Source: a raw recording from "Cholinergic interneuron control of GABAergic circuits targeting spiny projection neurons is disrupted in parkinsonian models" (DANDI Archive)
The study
The authors compare healthy mice with mouse models of Parkinson's disease, asking how striatal cholinergic interneurons, which release acetylcholine, act on GABAergic circuits that target spiny projection neurons.

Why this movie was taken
It is one of many repeated trials, collected to compare electrically evoked acetylcholine release between control and model mice; it was not chosen for what it shows. This is a Parkinson's model mouse (C57BL/6 male, keyword dopamine depletion; mouse 2, slice 4, field 1, trial 1). A live 280 µm sagittal slice of striatum is imaged by two-photon at 920 nm. GRAB-ACh3.0, a membrane sensor, brightens when it binds extracellular acetylcholine. Left: fluorescence, fixed contrast set for this movie. Right: dF/F against the 3 s before the pulse, from -20% (black) to +150% (white), more heavily smoothed. The field is a disc 50 µm across; black corners and central dot are unscanned. The clip has 240 frames over 12.28 s, about 51 ms apart, cut from 305 raw frames. A single electrical pulse is logged at 4.95 s, from an electrode outside the field. Frames are smoothed over three time points; motion and bleaching are uncorrected; fine flicker is photon noise. No structures are labelled.

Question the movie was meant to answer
Does the acetylcholine signal in this field change around a single electrical pulse, and if so when, where, by how much and for how long?

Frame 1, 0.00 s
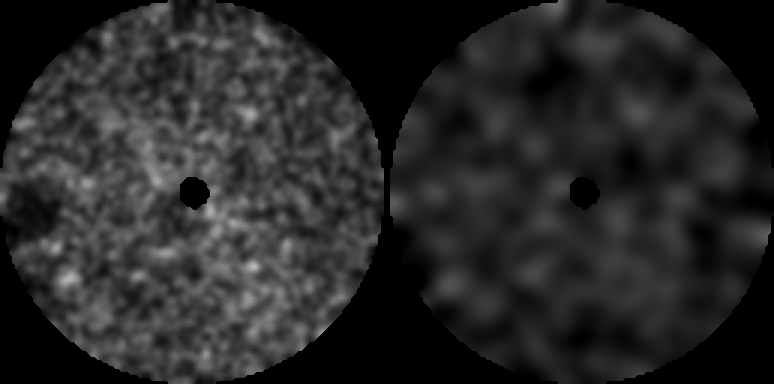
The striatal neuropil here is at rest, about five seconds before the pulse, and acetylcholine looks steady: dF/F sits near zero across the field, with only patchy departures at the scale of photon noise. Striatal acetylcholine comes mainly from cholinergic interneurons, about 1-2% of the neurons, whose dense axons reach most of the neuropil. In other work these cells fire spontaneously, even in slices (PMC8878708), and acetylcholinesterase clears what they release within a fraction of a second. Some resting tone is therefore likely, but dF/F is measured against that baseline and cannot reveal its absolute level.

GRAB-ACh3.0 sits in cell membranes, and its fine-grained fluorescence fits a dense mesh of thin processes, none of them individually traceable. A dark gap about 8 µm wide at the field's edge excludes the sensor; it is probably an unlabelled soma, a capillary or a small axon bundle.

The pulse should excite cholinergic axons directly, and perhaps also inputs that drive them. The sensor will then report the balance between release and breakdown. In this Parkinson's model, lost dopamine could weaken D2-receptor inhibition of release, while muscarinic autoreceptors, reported to weaken after dopamine lesions (PMC11578179), could also alter it; one trial cannot separate these.

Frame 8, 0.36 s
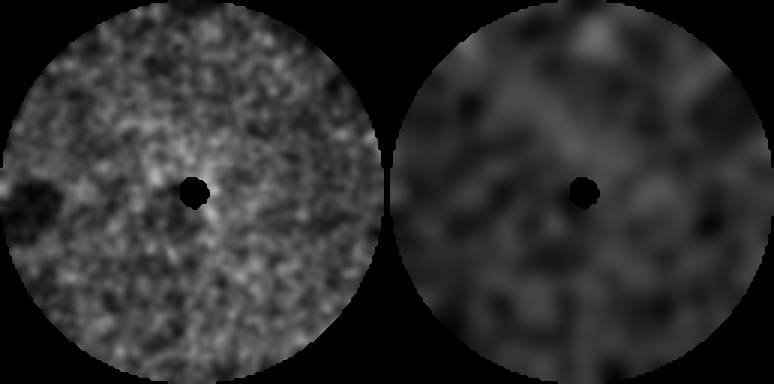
Acetylcholine across this patch of neuropil stays near its resting level until about 0.3 s, with small patches of sensor signal that come and go like photon noise, and then begins to rise. By 0.36 s the field-average dF/F climbs from about 4% to about 11%, strongest along a diffuse band running past the centre, and neuropil fluorescence brightens with it. A change shared by most of the field is several times the flicker of that average, so photon noise alone does not explain it.

The electrode has not fired, so the rise would probably come from spontaneous firing of cholinergic interneurons whose axons overlap in this neuropil. Slight movement of tissue through the focal plane is an alternative. So is settling as scanning starts, since several other recordings from this study show a smaller bump of 2-5% within their first 0.4 s. A real transient should grow or spread over the next few frames and then decay as acetylcholinesterase clears it.

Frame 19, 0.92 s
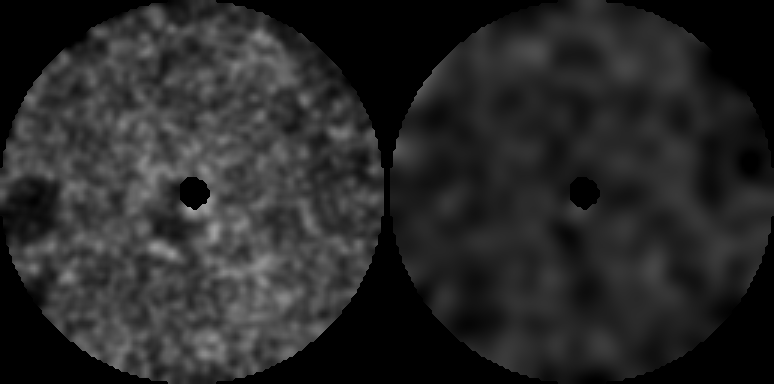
Acetylcholine around these processes rises modestly and then falls back, with no stimulus. The lift that began near 0.3 s spreads through nearly the whole field and peaks at 0.46 s, when dF/F averages about 15%; it reaches about 20% on one side and about 10% on the other. It then decays smoothly, with a time constant near 0.3 s, and is back to about 4% by 0.92 s. The field-average rise is about ten times its own flicker, so it is not photon noise, although the small patches inside it should not be read as release sites.

A sharp broad rise with a slower decay fits near-synchronous spontaneous firing in cholinergic interneurons whose axons overlap here, followed by clearance of the transmitter and sensor unbinding. That cause remains a guess, because nothing here reports firing. The tissue does not shift sideways measurably, and the uneven strength across the field argues against a simple change in illumination. Slight focal drift, or a contribution from the start of scanning, remains possible. Bleaching alone would not explain a rise followed by a fall.

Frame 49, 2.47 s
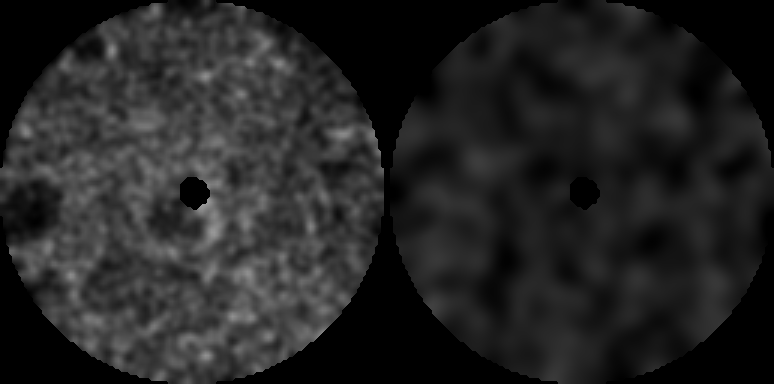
Acetylcholine around these processes shows no further release event for the next 1.5 s, and nothing like the broad lift at 0.46 s returns. Sensor dF/F drifts down gently from about 4% to about zero, a slow slide also seen in the study's other recordings, control included, and best explained by bleaching and not by falling acetylcholine. Its brighter and darker patches rearrange from one moment to the next, as photon noise would, without growing, spreading or decaying as a release event should.

In other slice work, cholinergic interneurons fire several times a second (PMC8878708). If they are active here, their release is probably too small, too scattered or too quickly hydrolysed to stand out, although a very brief event could be missed. The lack of a repeat suggests that the earlier lift, if it was release, needed unusually synchronous firing; it also leaves room for an effect of starting the scan.

The edge gap persists, and so does a smaller dim profile beside the field's centre with a patchy brighter margin. It could be a cell body or large process bordered by sensor-bearing membrane, but its identity is uncertain. Their stable positions argue against major tissue movement.

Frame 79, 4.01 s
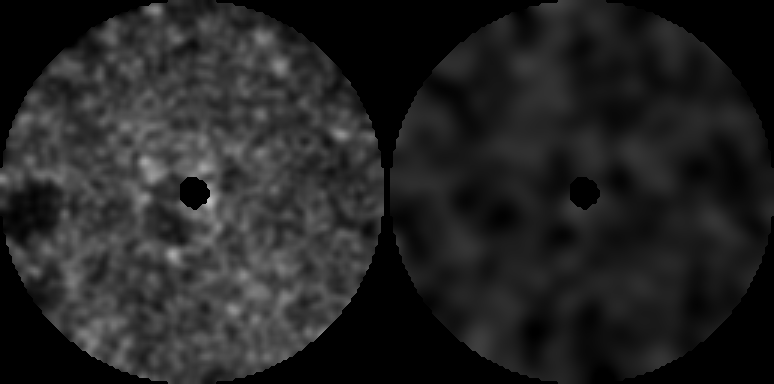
Acetylcholine around these processes shows no sustained change over this 1.5 s. The sensor's dF/F stays close to zero, with weak patches that rearrange between moments and never build into a broad rise. This interval lies inside the 3 s baseline window, so an average near zero is partly built in; the useful evidence is the lack of a coherent excursion. The lift at 0.46 s took about 0.3 s to fade, so another field-wide event of that size would have left a visible tail. Cholinergic interneurons may still be firing asynchronously, with acetylcholinesterase keeping each contribution below the noise.

The dim profile beside the centre, about 7 µm wide, keeps its place and has a recurring bright spot on its margin without a matching lasting rise in dF/F. That spot therefore probably reflects more sensor-bearing membrane, not local release. The profile could be a small soma cut off-centre or a large dendrite.

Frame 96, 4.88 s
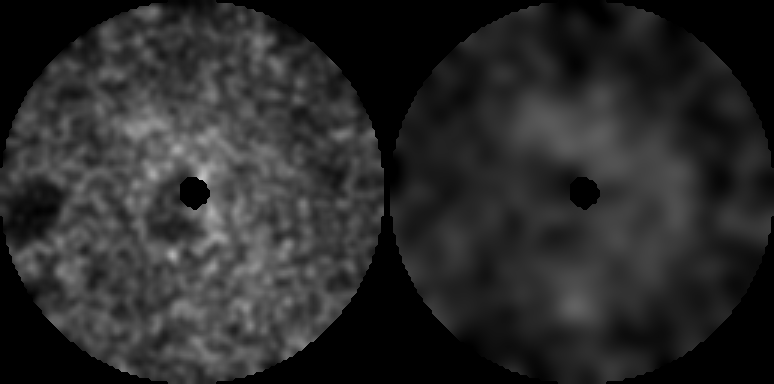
Acetylcholine around these processes has probably begun to rise. After near-baseline flicker through 4.83 s, sensor dF/F at 4.88 s is about 15-25% across much of the central neuropil, and raw fluorescence brightens there too. The lift is broader and more coherent than the preceding noise, as expected if many cholinergic varicosities release together and their transmitter pools. It is weaker over the dim profile beside the centre, which fits less responsive sensor membrane there.

The label precedes the logged pulse by about 70 ms, but each image averages three time points, so the next one, which may span the pulse, could have leaked in. Early evoked release is therefore the likeliest reading, with a spontaneous burst as the alternative. The rim is still at baseline; because the disc is scanned over time, that may reflect scan order and not acetylcholine spreading outward. A steep further rise would favour evoked release.

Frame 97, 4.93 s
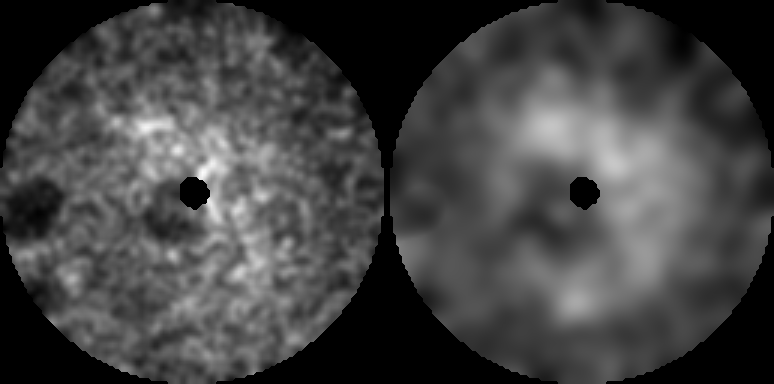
Acetylcholine rises steeply around these processes within about 50 ms, which strongly favours evoked release over a spontaneous burst. Sensor dF/F climbs from 15-25% to about 55-80% across the central neuropil, with patches near 100%, far beyond any earlier flicker. The pulse probably fired many cholinergic axons almost together, so their varicosities released faster than acetylcholinesterase could hydrolyse the transmitter. Because each image mixes three time points, the true onset is probably sharper than this and the amplitude is still diluted.

The dim profile beside the centre stays near 20%, outlined by responding neuropil, which supports a soma or large dendrite with little sensor inside. The brightest patches may mark denser varicosities or more responsive membrane; one frame cannot separate these.

The rim reaches only about 15-25%. If the scan reaches the centre after the rim, the pulse would appear there first. The same centre-first onset, on the same frames, appears in other recordings of this study from different slices and mice, control included, so it is best read as scan order and not as acetylcholine spreading outward.

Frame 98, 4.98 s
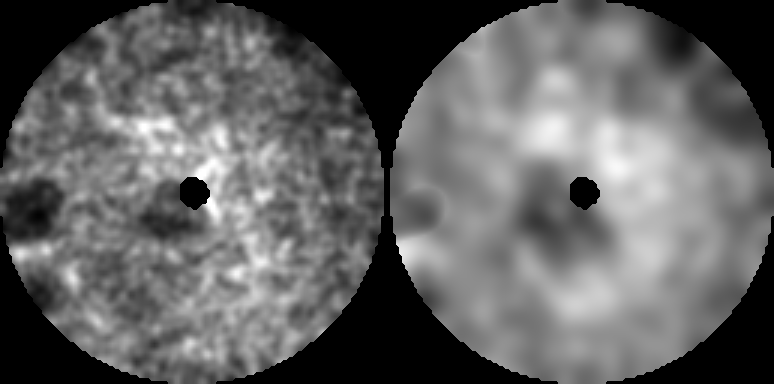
Acetylcholine is now raised throughout nearly all of this neuropil, as expected if one pulse recruited many overlapping cholinergic axons at once. Sensor dF/F reaches about 85-115% across much of the central neuropil, with patches near 130-145%, and most of the rim jumps from 15-25% to about 55-75%. This catch-up within one frame favours scan order and three-point averaging over acetylcholine spreading outward from the centre, though a remaining centre-to-rim difference could still be real.

The brightest central patches were already bright at 4.93 s, but the two images share data, so that persistence is weak evidence; if real, they could mark denser release sites or more responsive membrane. The dim profile beside the centre lags at roughly 35%, and the edge gap gains little brightness in absolute terms, both consistent with little sensor inside and some signal blurred in from surrounding neuropil. A small patch at the far rim has risen only to about 10-15% and is dim in raw fluorescence, so it probably has little sensor, not little acetylcholine. Release and sensor binding still outpace clearance, so the peak is not yet established.

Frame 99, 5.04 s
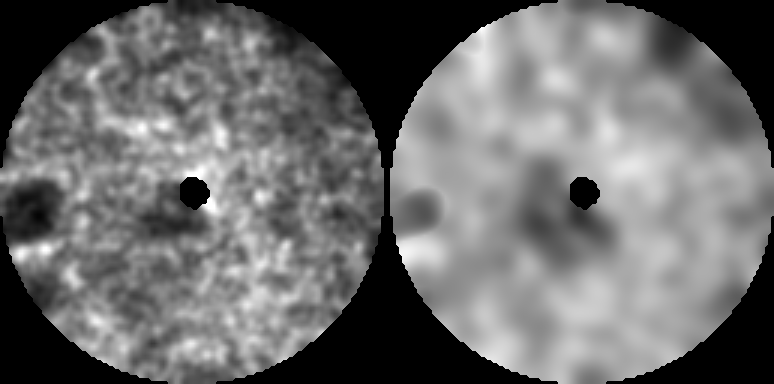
Acetylcholine is now raised almost evenly across this neuropil, and the early rise seems to be levelling off. The outer neuropil climbs from roughly 55-75% to 70-100% dF/F, while the central neuropil eases slightly to about 85-105% and its brightest patches fall from about 140% to 115-130%. The field as a whole averages about 85%. The loss of most of the centre-to-rim difference supports near-simultaneous release from many axons, seen through scan timing and three-point averaging. Diffusion outward from a central source is less likely, because acetylcholinesterase should limit its reach.

The profile beside the centre reaches only about 40% and the edge gap about 50%, as expected if both contain little responsive sensor.

Sensor binding and unbinding may now be close to balance at the centre, but acetylcholine itself could already be falling, because sensor unbinding adds its own delay.

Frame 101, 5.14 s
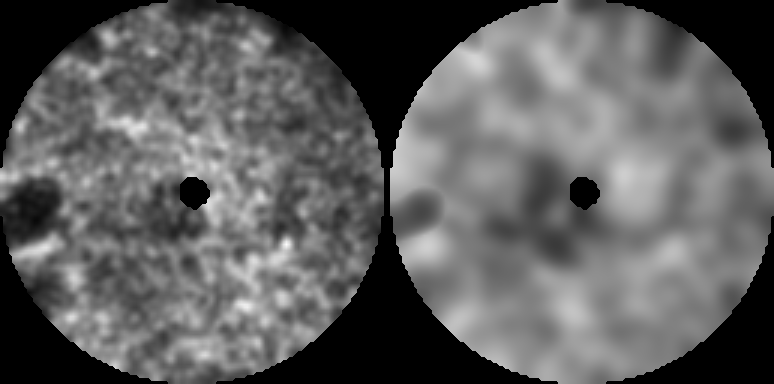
Acetylcholine around these processes is now being cleared faster than it is released, so the evoked transient has passed its peak. Sensor dF/F across most of the neuropil slips from about 80-100% at 5.04 s to 70-90%, then to about 60-80% at 5.14 s, and raw fluorescence dims with it. The field-wide peak therefore falls near 5.04 s, within about 100 ms of the pulse, although three-point averaging blurs its time and height.

The fall is broad, as expected if acetylcholinesterase hydrolyses transmitter throughout the neuropil while release subsides. Sensor unbinding adds its own delay, so free acetylcholine has probably dropped further than the signal shows. Bleaching is unlikely to cause such an abrupt reversal.

Part of the rim bordering the edge gap and a patch beside the centre stay near 105%. Both were also among the brightest places at the peak, so a larger local response could explain them as well as slower local clearance. The sensor-poor zone by the centre stays lowest, at about 35%.

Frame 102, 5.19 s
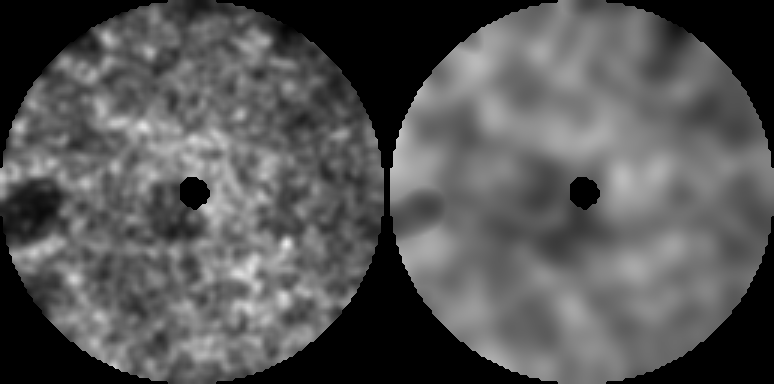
Clearance of acetylcholine continues to outpace release throughout this neuropil, so the evoked transient keeps falling without a visible second wave of release. Sensor dF/F across most processes drops from about 60-80% to 50-70%, and the field average is roughly a third below its level at 5.04 s after only 150 ms. Acetylcholinesterase breaking down free transmitter and GRAB-ACh3.0 releasing what it has bound both shape this fall, and the signal alone cannot yet divide it between them.

The rim bordering the edge gap falls in proportion to the rest, from about 107% to 89%, so it behaves like a place with a larger response and not one that clears more slowly. One patch beside the centre stays near 85%, with its brightest part near 105%; it has led for longer than three-point averaging would hold one noisy image, so it is unlikely to be a single flicker. The weakly responding zone, at about 30%, changes outline between frames and extends beyond the dim profile, so its shape is partly noise.

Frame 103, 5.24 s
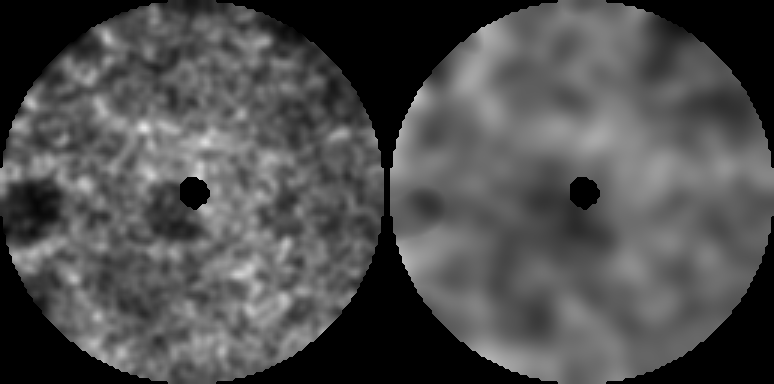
Acetylcholine signalling keeps declining throughout this neuropil, with breakdown and sensor unbinding still outrunning any remaining release. Sensor dF/F over most processes slips to about 40-60%, a little under 60% of its level at 5.04 s, and no new field-wide rise interrupts the fall. One pulse therefore seems to have produced one brief bout of release, although weak later release could hide beneath the decay.

This rate corresponds to a time constant of roughly 0.35-0.4 s if the decay is exponential and returns to baseline. A recording from another slice of this mouse decays with a time constant near 0.2 s, so GRAB-ACh3.0 can follow a faster fall and its unbinding alone probably does not set the rate here. In other striatal slices, blocking acetylcholinesterase prolongs the same sensor's signal (PMC13449880), which also points to the persistence of transmitter.

The bright patch beside the centre stands at about 70%, clearly above its surroundings, so it is falling more slowly than the rest. The sensor-poor zone by the centre remains weakest, near 20-25%.

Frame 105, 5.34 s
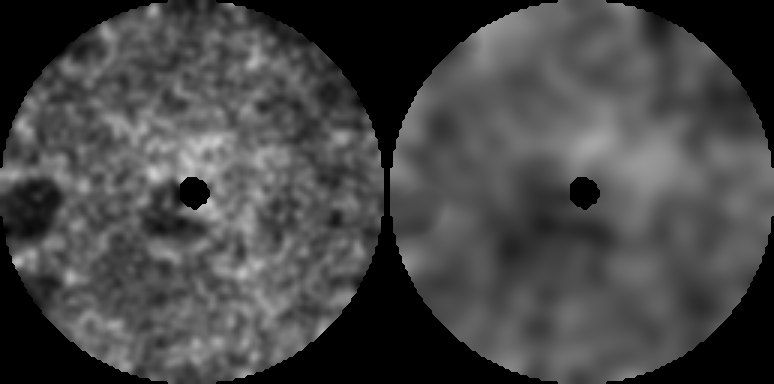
Acetylcholine signalling keeps fading throughout this neuropil, but more slowly. Sensor dF/F over most processes slips to roughly 30-45% in 100 ms, a field-average drop of about 10 points, whereas a drop of that size took about 50 ms just after the peak. That flattening is expected if the signal is returning exponentially to baseline: a time constant near 0.4 s predicts about 40% now, as seen. Acetylcholinesterase and sensor unbinding together could give this curve; a small amount of continuing release cannot be excluded.

The neuropil beside the centre departs from that course. It holds at about 70-75% while the field falls from about 50% to 40%, and it is bright in raw fluorescence too. This hold is well beyond the three-point averaging and several times the noise of such a patch. Slower local clearance or a little further local release could cause it; slight focal drift is less likely, because nearby structures keep their places. The nearby sensor-poor zone falls to about 10%, with its outline still changing, so its exact extent remains uncertain.

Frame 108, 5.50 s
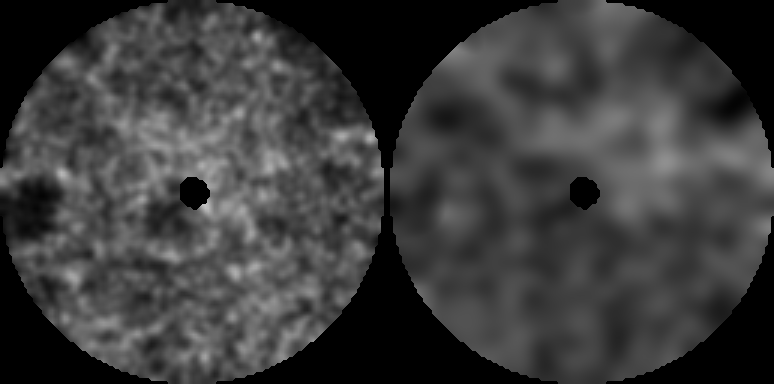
Acetylcholine signalling keeps fading across this neuropil, and the decline is now gradual. Sensor dF/F over most processes slips from about 30-45% to 20-35% in 160 ms. A time constant near 0.4 s predicts about 27% by now, so the field still follows a single exponential and needs no added slow phase. Breakdown of residual transmitter and GRAB-ACh3.0 unbinding would account for it; weak continuing release remains possible, but no new field-wide rise supports it.

The neuropil beside the centre still leads at about 50-70%, so its excess persists now that it declines with the rest. A smaller patch beside the edge gap stands near 40-50% but is within a few times its own noise. Slower local clearance or prolonged local release could explain the patch by the centre. The dim profile keeps its usual contrast with the neuropil, which argues against focal drift as the main cause. Dim rim patches near or below zero are probably noise, not local loss of acetylcholine.

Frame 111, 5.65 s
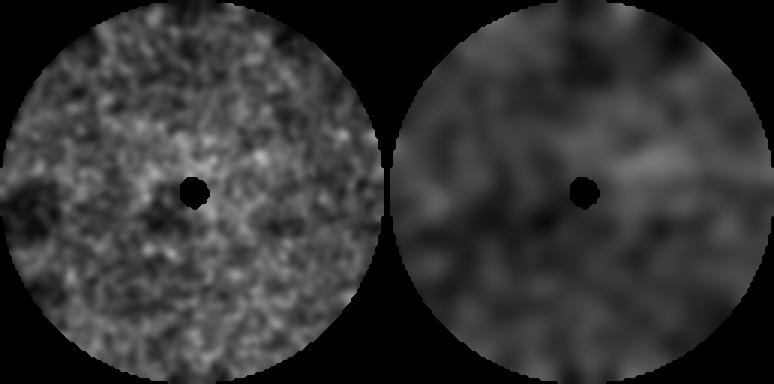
Acetylcholine signalling keeps settling toward its resting level, and one brief bout of release still accounts for the course of the field as a whole. Sensor dF/F over most processes slips from about 20-35% to 10-25% in 150 ms, averaging about 17%, without a new rise. A time constant near 0.4 s predicts about 18%, so the decay remains a simple exponential. Residual transmitter or a small late release could be hidden within it, but nothing here requires either.

The neuropil beside the centre still leads at roughly 45-55%, now as an elongated patch whose outline keeps changing. It took about 0.55 s to fall to half its peak, twice as long as the field. Its long persistence suggests a real difference in local clearance, release or sensor response, but its exact shape is noise. The patch beside the edge gap no longer stands out, so it was probably noise and not slower clearance. The central dim profile is still in place.

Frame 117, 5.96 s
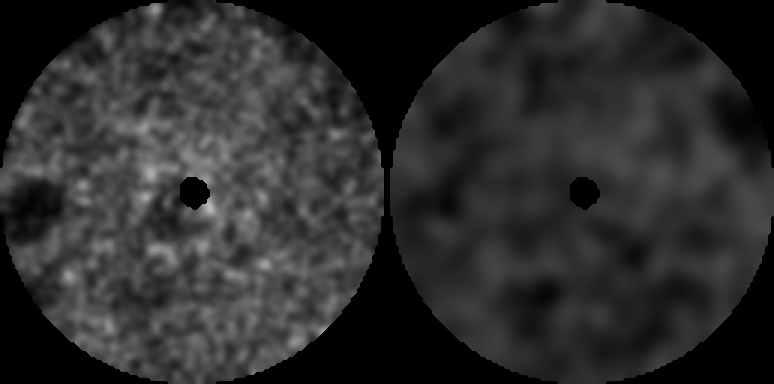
Acetylcholine signalling has returned close to its resting level about one second after the pulse, with no second field-wide bout of release. Sensor dF/F over most processes eases to about 5-15%, averaging 9%, through flicker nearly as large as the remaining signal. A time constant near 0.4 s predicts about 8%, so the whole fall since the peak fits one exponential. Residual transmitter and GRAB-ACh3.0 unbinding could both contribute to what remains.

The neuropil beside the centre falls from roughly 45-55% to 20-25% and hardly stands out now. A fixed baseline underestimate should have left it bright, so its fading weakens that explanation; slower local clearance, further local release or a stronger sensor response remain possible. The sensor-poor zone by the centre has also merged with its surroundings in dF/F, although its dim profile remains faintly visible. That fits a smaller response there, which shows only while acetylcholine is raised.

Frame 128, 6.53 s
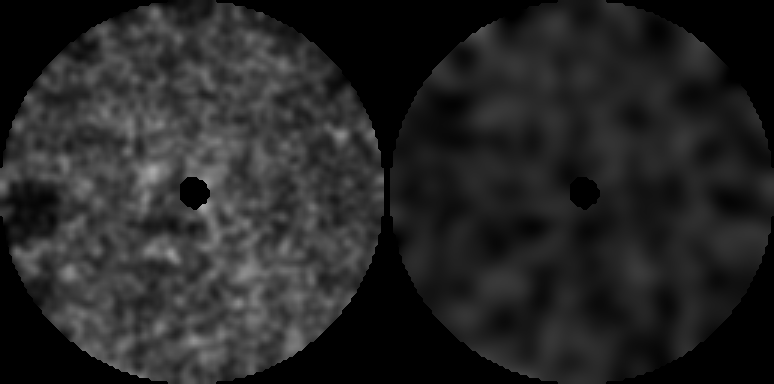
Acetylcholine signalling has essentially returned to its pre-pulse level about 1.5 s after the pulse, so this field recovers fully from one brief bout of release. Sensor dF/F over most processes eases from about 5-15% to near zero, reaching about 4% by 6.3 s, and then only flickers. Reaching baseline makes a lasting rise in release unlikely.

In other work, cholinergic interneurons can pause after strong activation, which would lower any resting acetylcholine, but such pauses are reported to be lost in parkinsonian animals (PMC12187130). No clear dip below baseline appears here. A small one could hide in the noise, and uncorrected bleaching could imitate one. A bright spot at 6.17 s is isolated and gone by 6.27 s, so it is probably noise.

The neuropil beside the centre no longer leads in dF/F, so its slower return was temporary. The edge gap keeps its place, which argues against a large sideways shift.

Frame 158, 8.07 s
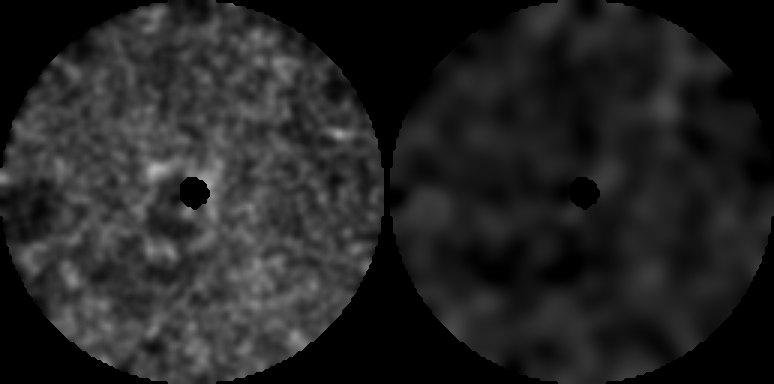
Acetylcholine around these processes stays near its pre-pulse level through about 3 s after the pulse, with no second bout of release. Sensor dF/F hovers around zero, perhaps a few percent lower by 8.07 s than at 6.53 s, and its weak patches rearrange without building into a broad rise. Clearance therefore appears complete at this sensitivity. A slight fall could reflect a small loss of resting acetylcholine if cholinergic interneurons had paused, but uncorrected bleaching would look the same, and such pauses usually last less than a second or so in other work. Asynchronous firing may have resumed unseen.

The dim profile beside the centre becomes sharper at 7.30 s, with a bright margin and dF/F falling to about -20% within it, then recovers by 7.81 s. Few photons come from this sensor-poor structure, so noise or slight focal drift explains that dip better than local loss of acetylcholine. Its outlined form supports a soma or large dendrite.

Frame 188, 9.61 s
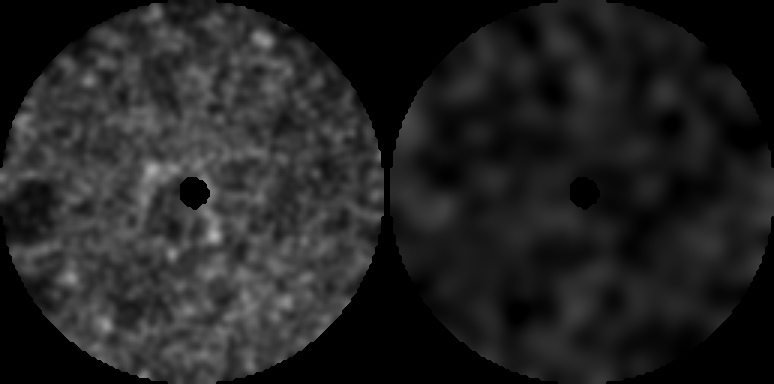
Acetylcholine around these processes stays close to its pre-pulse level through about 4.7 s after the pulse, with no sign of delayed or rebound release. Sensor dF/F sits a few percent below zero, and its weak patches change place between moments without growing into a broad rise. Cholinergic interneurons may be firing asynchronously again, but their release would be too small or too quickly hydrolysed to show here.

The slight deficit noted at 8.07 s deepens a little, from about 1.5% to about 3% of baseline. A pause in interneuron firing should have ended by now, and the signal was already sliding before the pulse, as it does in the study's other recordings. Slow bleaching therefore explains the deficit better than lost resting acetylcholine.

The dim profile beside the centre again shows a partial bright margin at 8.58 and 9.61 s without a matching dF/F rise, which supports sensor-bearing membrane around a soma or large dendrite and not local release.

